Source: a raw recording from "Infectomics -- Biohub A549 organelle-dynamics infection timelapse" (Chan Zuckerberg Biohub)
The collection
Live A549 human lung adenocarcinoma cells carrying fluorescent reporters are filmed in 3D over time on Mantis, a combined label-free and light-sheet microscope, to follow organelles with and without flavivirus infection. With this marker there are 30 fields labelled dengue and 6 uninfected. Nobody chose this field for what it shows.
This movie: well D4, dengue virus at MOI 5. Left panel, fluorescence: green is SEC61B (endoplasmic reticulum); magenta is pAL40, a viral infection reporter. The record does not explain pAL40; from general knowledge, such sensors are anchored in the endoplasmic reticulum and move to the nucleus once cut by the viral protease. Right panel: label-free phase of the same field, one plane. 67 frames, 30 min apart, 3 to 36 h after infection (taking the archive's 'hours post perturbation' as the first frame); 0.227 µm per pixel. Fluorescence is a projection that may miss part of the cells' depth, shown with gamma 0.7 and fixed contrast; the brightest parts can saturate. Bleaching, drift and focus are uncorrected. The uninfected wells are in row C, which looks unlike row D whatever the label, so comparison is limited.

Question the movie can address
Do the distribution and brightness of the two markers, and the shape and number of the cells, change over time, and if so when and in which cells?

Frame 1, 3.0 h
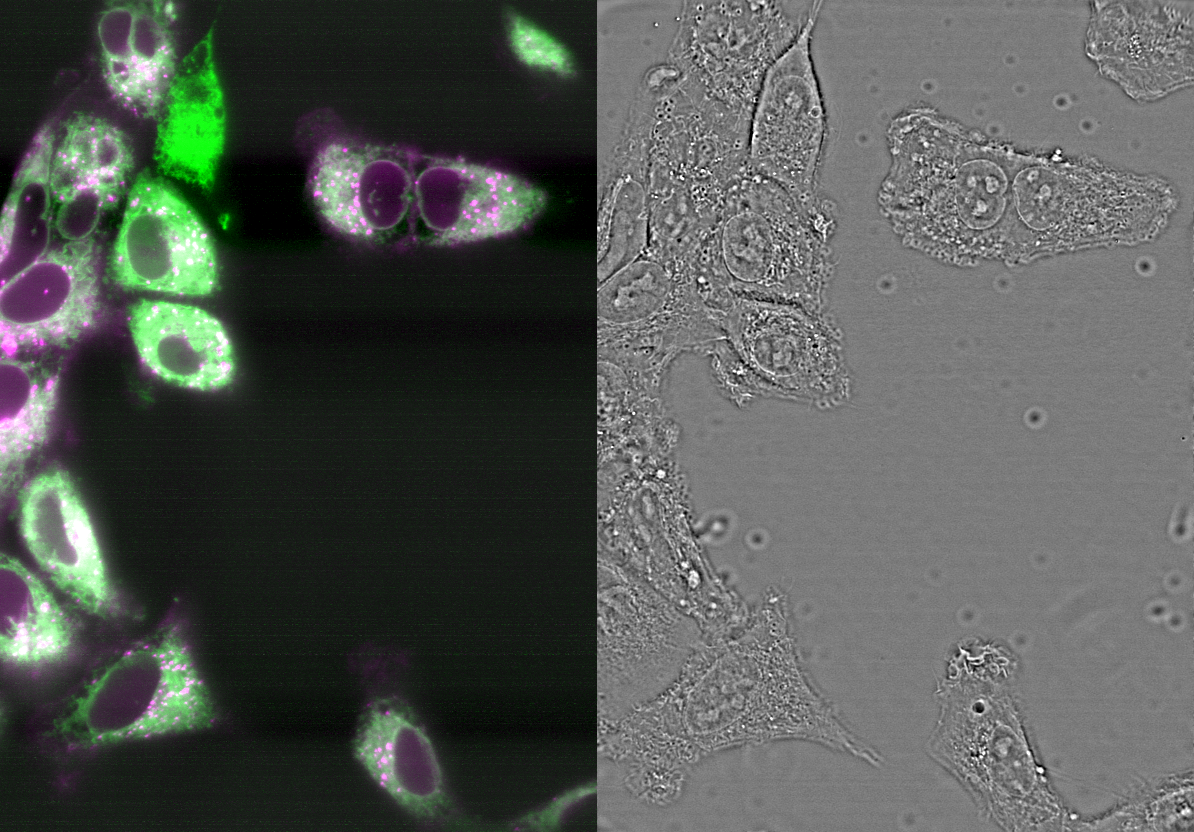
These A549 lung carcinoma cells carry SEC61B, a subunit of the channel that feeds new proteins into the endoplasmic reticulum (ER), so it marks the membrane network that dengue will need. In other work, dengue enters through endosomes, translates its genome as one polyprotein at the ER and remodels that membrane into replication compartments. The viral protease NS2B-NS3 cuts the polyprotein there, and pAL40 probably reports that cut by releasing a fragment that enters the nucleus. The film can test when this happens in each cell, and whether ER collapse or cell loss follows.

At 3 h the cells look healthy: they are flat and attached, with distinct nucleoli, at the edge of a sparse colony beside open substrate. SEC61B fills the cytoplasm as a mesh and outlines several nuclei, as an intact ER should. pAL40 overlaps that mesh and also sits in bright puncta, perhaps lysosomes or reporter aggregates. Several nuclei already hold diffuse pAL40, probably too early for much viral protease, so this is more likely a baseline to measure against than proof of infection. Expression varies: one spindle-shaped cell is rich in SEC61B with almost no visible pAL40, so it may be unable to report infection.

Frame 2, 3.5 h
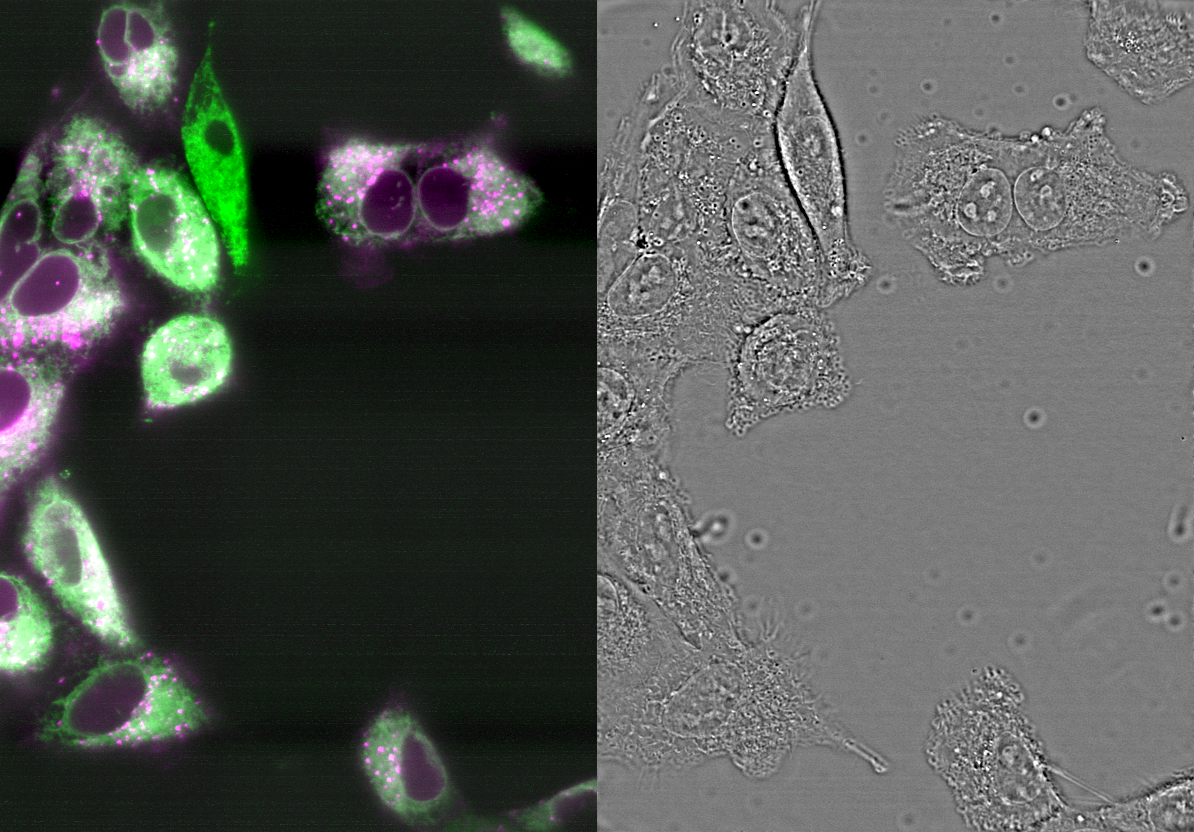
The cells are mainly migrating, with no clear sign yet of viral protease activity. The SEC61B-rich spindle cell slides along the colony edge between its neighbours and the open substrate, its front advancing while a thin tail trails behind. Its ER lengthens with the body and now shows a clear nuclear gap. The cell just below draws its ER into a rounder mass, but phase shows it still spread and attached, so this is probably a change of shape rather than death.

The paired cells on the open substrate withdraw one protrusion and push out ruffled ones elsewhere, as A549 cells do when exploring, probably through actin assembly. Those thin edges hold faint pAL40 with almost no SEC61B, so some reporter probably lies outside the ER, perhaps in the cytosol. A free pool like that could also fill nuclei without infection, which supports reading the nuclear pAL40, little changed here, as baseline.

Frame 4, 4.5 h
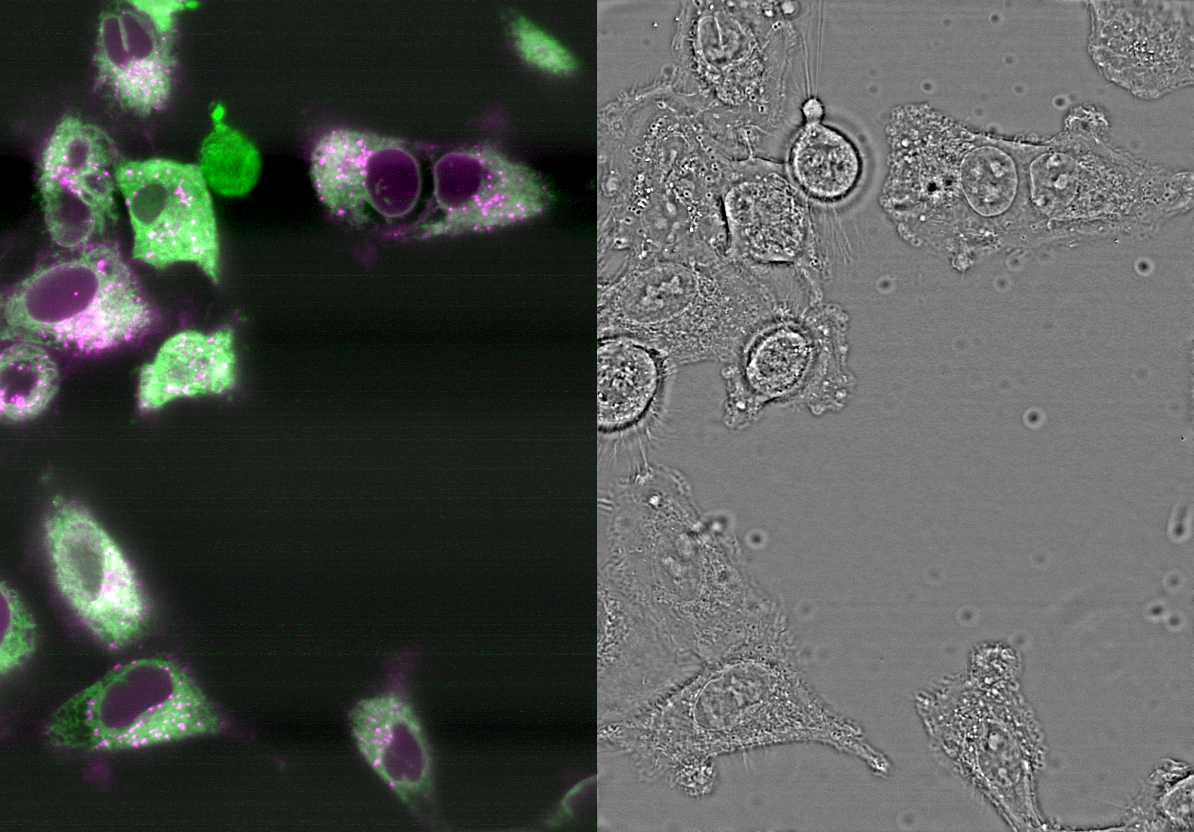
Two cells at the colony edge round up, probably to enter mitosis rather than because of the virus. The SEC61B-rich spindle cell is still elongated with a clear nuclear gap at 4.0 h. By 4.5 h it is a sphere with no evident gap, holding ER in a small knob where its tail was. A left-hand neighbour rounds over the same half hour. Its SEC61B forms a peripheral ring around an irregular, pAL40-containing centre, as when ER is pushed outward by a spindle. Both keep fine retraction fibres, typical of mitotic rounding; early apoptosis remains possible, and division or fragmentation should decide. If the nuclear envelope has opened, pAL40 could mix between compartments without protease, so nuclear signal near divisions needs caution.

The two ER-bright cells beside the spindle cell contract into thicker, angular shapes. The paired cells' nuclei move apart, leaving an ER-poor gap. Nuclear pAL40 in non-rounded cells shows no clear rise.

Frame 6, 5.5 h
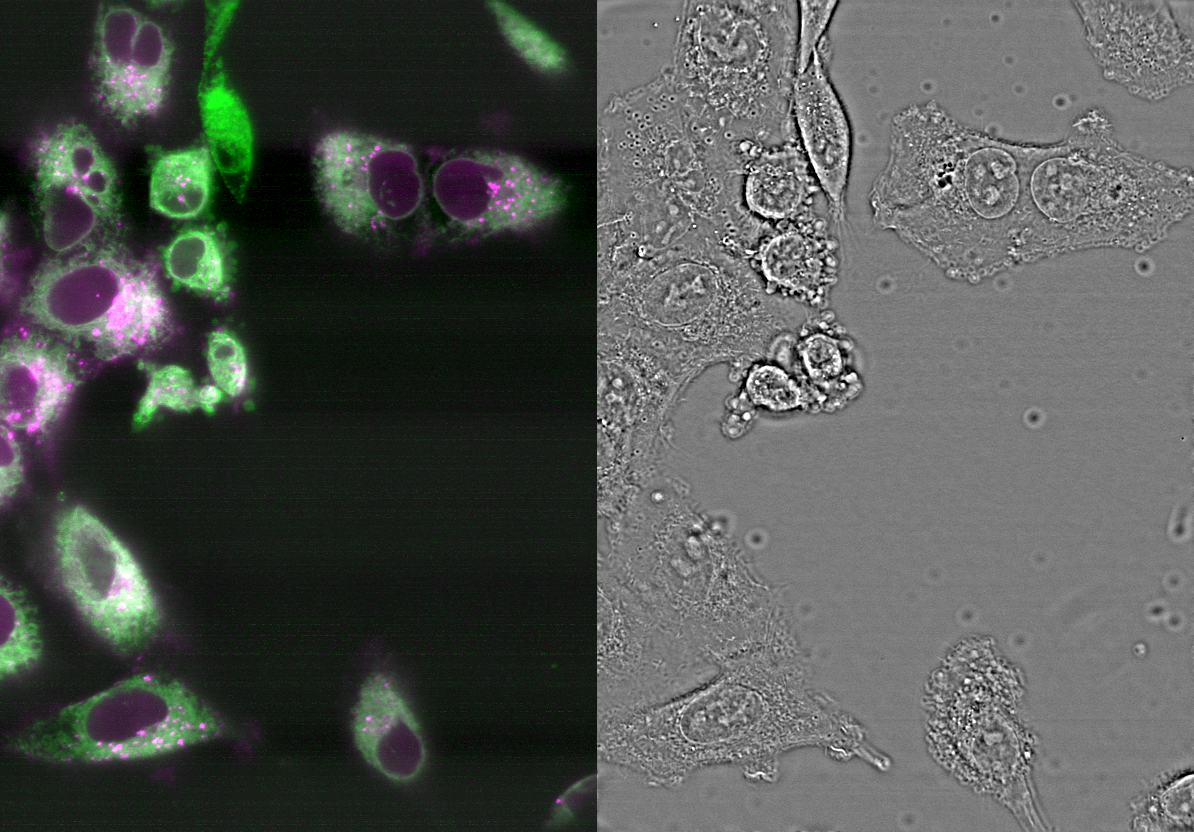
Division now explains most of the rounding, and within an hour four cells at the colony edge appear to become eight. The SEC61B-rich sphere splits into two bodies joined by a long thread, probably an intercellular bridge, and both soon lengthen. The left-hand neighbour yields two cells that are already respreading. The two ER-bright cells, whose contraction I had read as a change of shape, were probably preparing to divide. At 5.0 h they are spheres with SEC61B in curved peripheral sheets, as in mitosis, and by 5.5 h each is a pair. Their similar timing and brightness suggest they are sisters.

These pairs bleb heavily, as cortical actomyosin often does at mitotic exit. Nuclei outlined by ER in the upper pair favour division; the irregular lower pair could still be dying.

The left-hand daughters already hold nuclear pAL40, so division and reimport could place it there without protease. Undivided nuclei show no clear rise.

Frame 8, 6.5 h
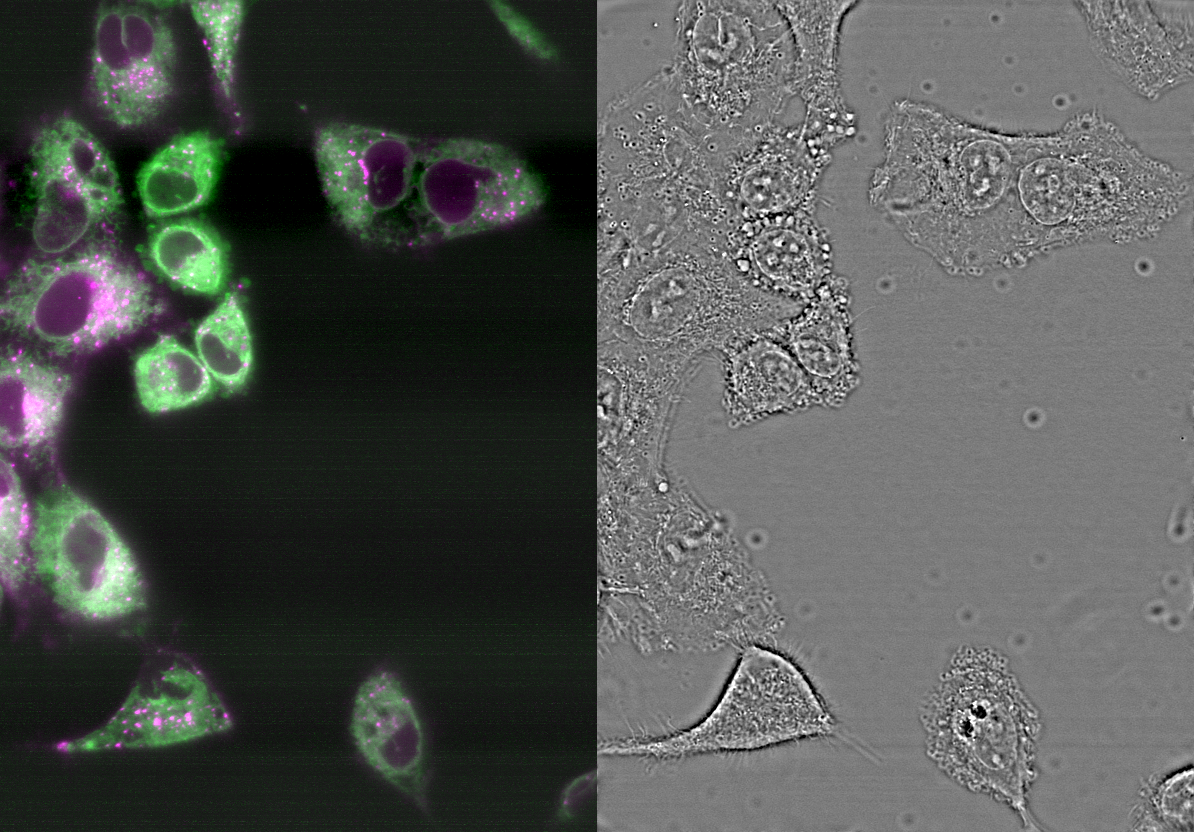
The two ER-bright sisters have completed division, so I can drop my concern that the irregular lower pair was dying. By 6.0 h each of the four daughters has a smooth nucleus enclosed by SEC61B, and by 6.5 h nucleoli are visible in phase and the bodies are larger and flatter. Blebbing falls over the same hour, as expected when cortical tension relaxes and adhesions reform. Their nuclei hold only faint pAL40, so mitosis alone need not load a nucleus strongly, though these cells also seem to express less reporter than their neighbours.

The elongated cell at the bottom of the colony changes abruptly after 6.0 h. It goes from flat, with a clear pAL40-filled nucleus, to a thick triangle with retraction fibres and no distinct nuclear outline. It is probably entering mitosis as the sisters did, but simple retraction could also hide the nucleus.

Elsewhere, nuclear pAL40 shows no clear rise and the ER stays reticular, so infection is still not evident.

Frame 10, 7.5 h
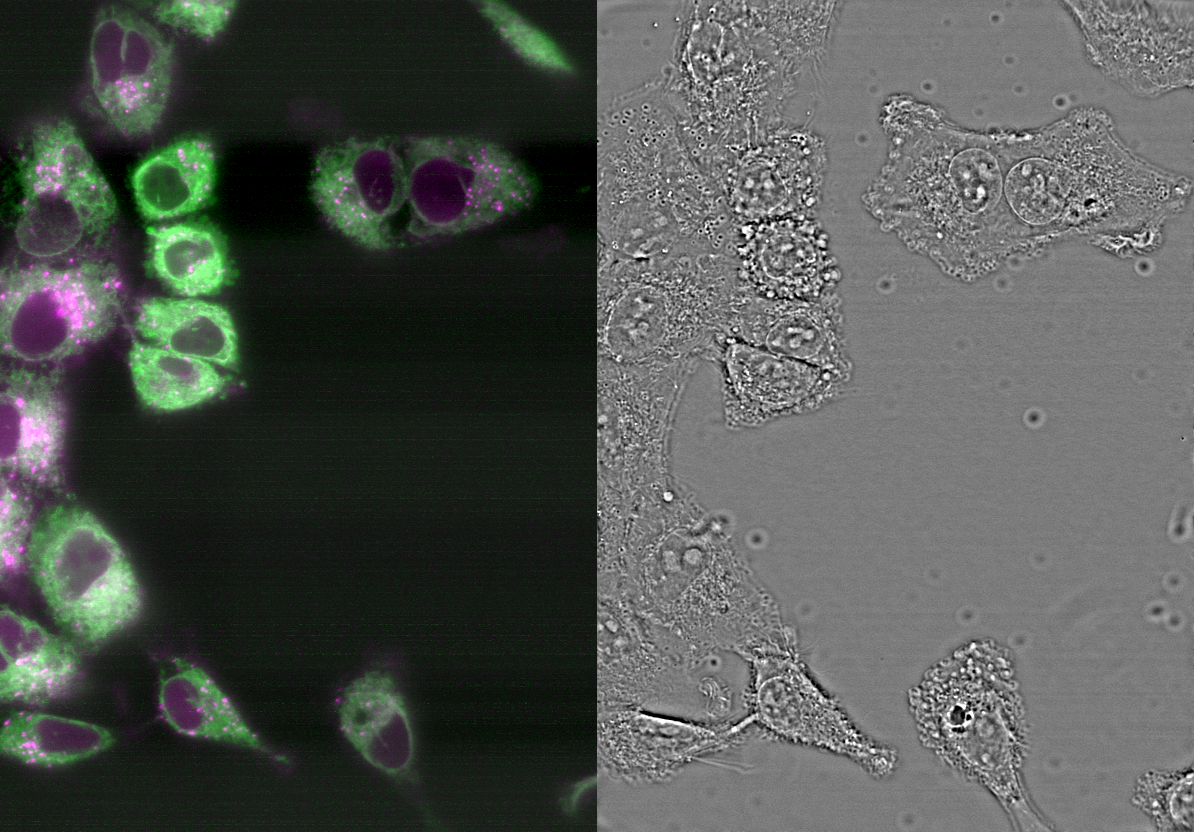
The elongated cell at the bottom of the colony has divided, which supports mitosis over simple retraction. By 7.0 h it is two bodies joined by a thin thread, probably the intercellular bridge, and each holds a small nucleus with pAL40 puncta clustered beside it. By 7.5 h the daughters are flattening, SEC61B outlines larger nuclei as envelopes re-form and expand, and the thread persists.

Diffuse pAL40 now clearly fills both nuclei, as it did the parent's. Refilling within about half an hour suggests a nuclear-permitted reporter pool that re-enters after mitosis. Protease activity can't be excluded, but this makes nuclear pAL40 alone weak evidence of infection.

Among the four ER-bright daughters, the lower two press together along a straight contact. One of the upper two remains ringed with blebs, so cortical settling is less uniform than I implied. In undivided cells the ER stays reticular and nuclear pAL40 shows no clear rise.

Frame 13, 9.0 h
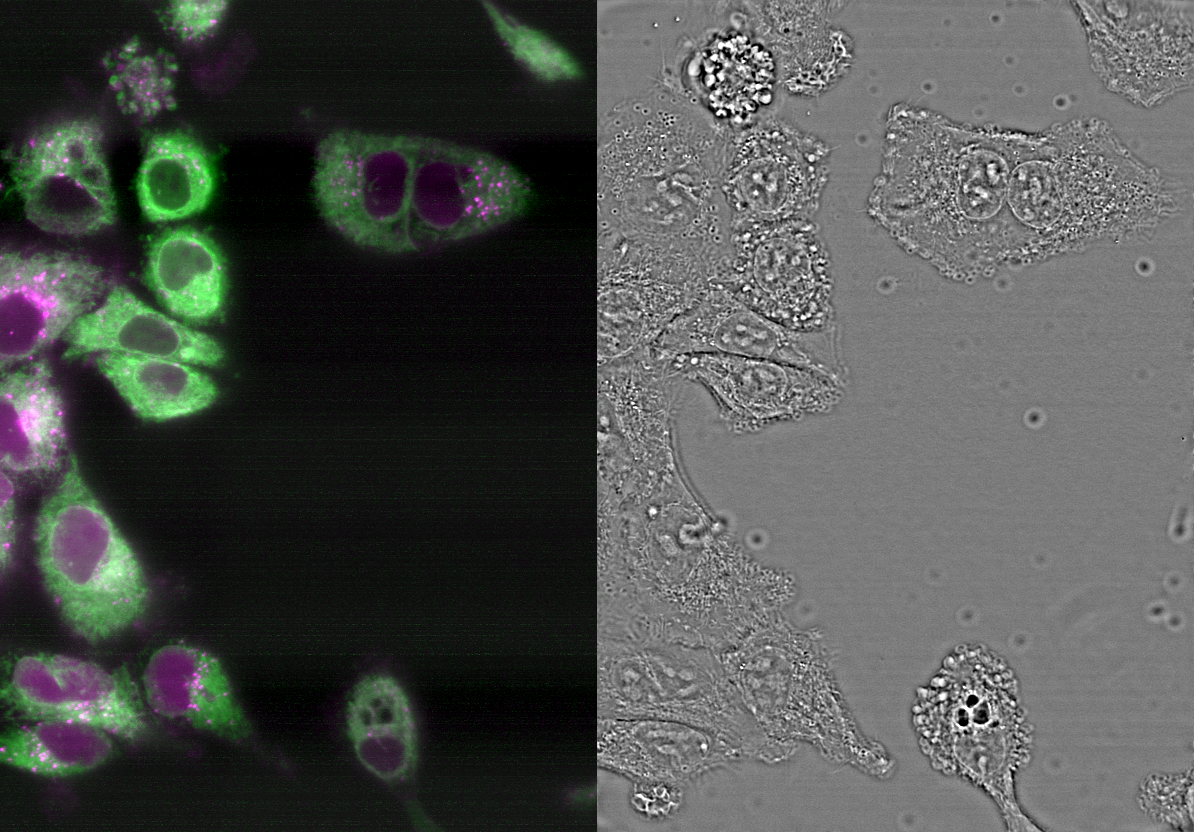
One cell at the top of the colony dies, probably by apoptosis. It is spread, with a folded or double nucleus, at 7.5 h and narrower at 8.0 h. By 8.5 h it has rounded up with large blebs, and by 9.0 h it is a cluster of small bodies with SEC61B and pAL40 split among them. Caspase-driven actomyosin contraction typically breaks cells up this way; the earlier dividing cells instead produced smooth nuclei and respread. Nuclear pAL40 did not clearly rise beforehand, so dengue is not shown to be the cause.

The bottom daughters lose their visible bridge by 8.5 h, probably through abscission, and their pAL40-filled nuclei enlarge. Just above them, an undivided cell's nuclear pAL40 becomes somewhat clearer, a possible early protease signal, though flattening or focus could contribute.

The isolated cell at the bottom goes from one prominent vacuole to about three. They exclude SEC61B, so they are more likely swollen endosomes or macropinosomes than dilated ER.

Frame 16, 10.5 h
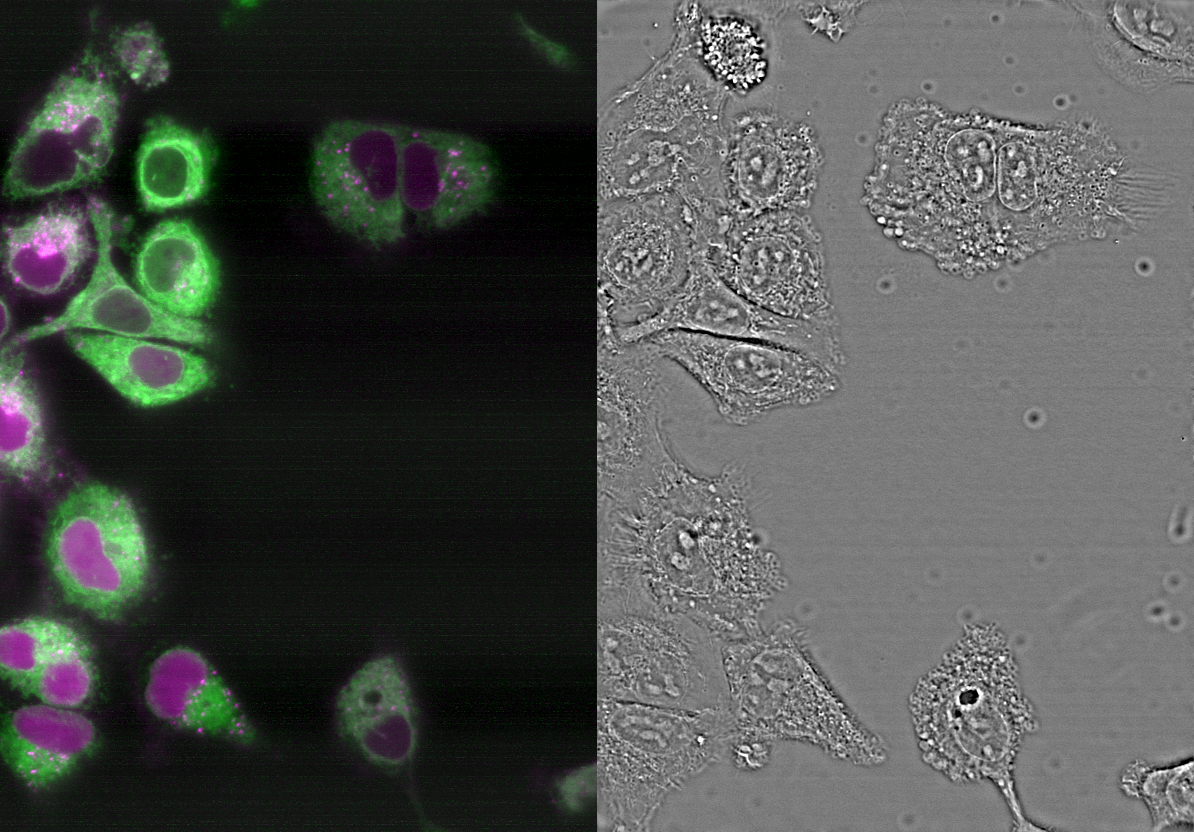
Viral protease activity now becomes a likely explanation for nuclear pAL40 in some cells. In the undivided cell above the bottom group, nuclear pAL40 brightens at each step from 9.0 to 10.5 h while its cytoplasm becomes relatively richer in SEC61B, as expected if NS2B-NS3 cuts the ER-anchored reporter. This cell has not just divided, so post-mitotic refilling doesn't explain the rise. It does retract its upper extension and its nucleus narrows, so thickening may add to the signal. The bottom group's nuclei brighten too, although recent division complicates those. The paired cells on open substrate stay dim, which argues against a field-wide brightness change. SEC61B still surrounds the nuclei, so ER collapse is not evident.

A left-hand cell rounds sharply by 10.0 h and respreads around a smaller nucleus by 10.5 h, probably after division, with its sister at the field edge.

In the isolated bottom cell, three vacuoles become one, perhaps by fusion.

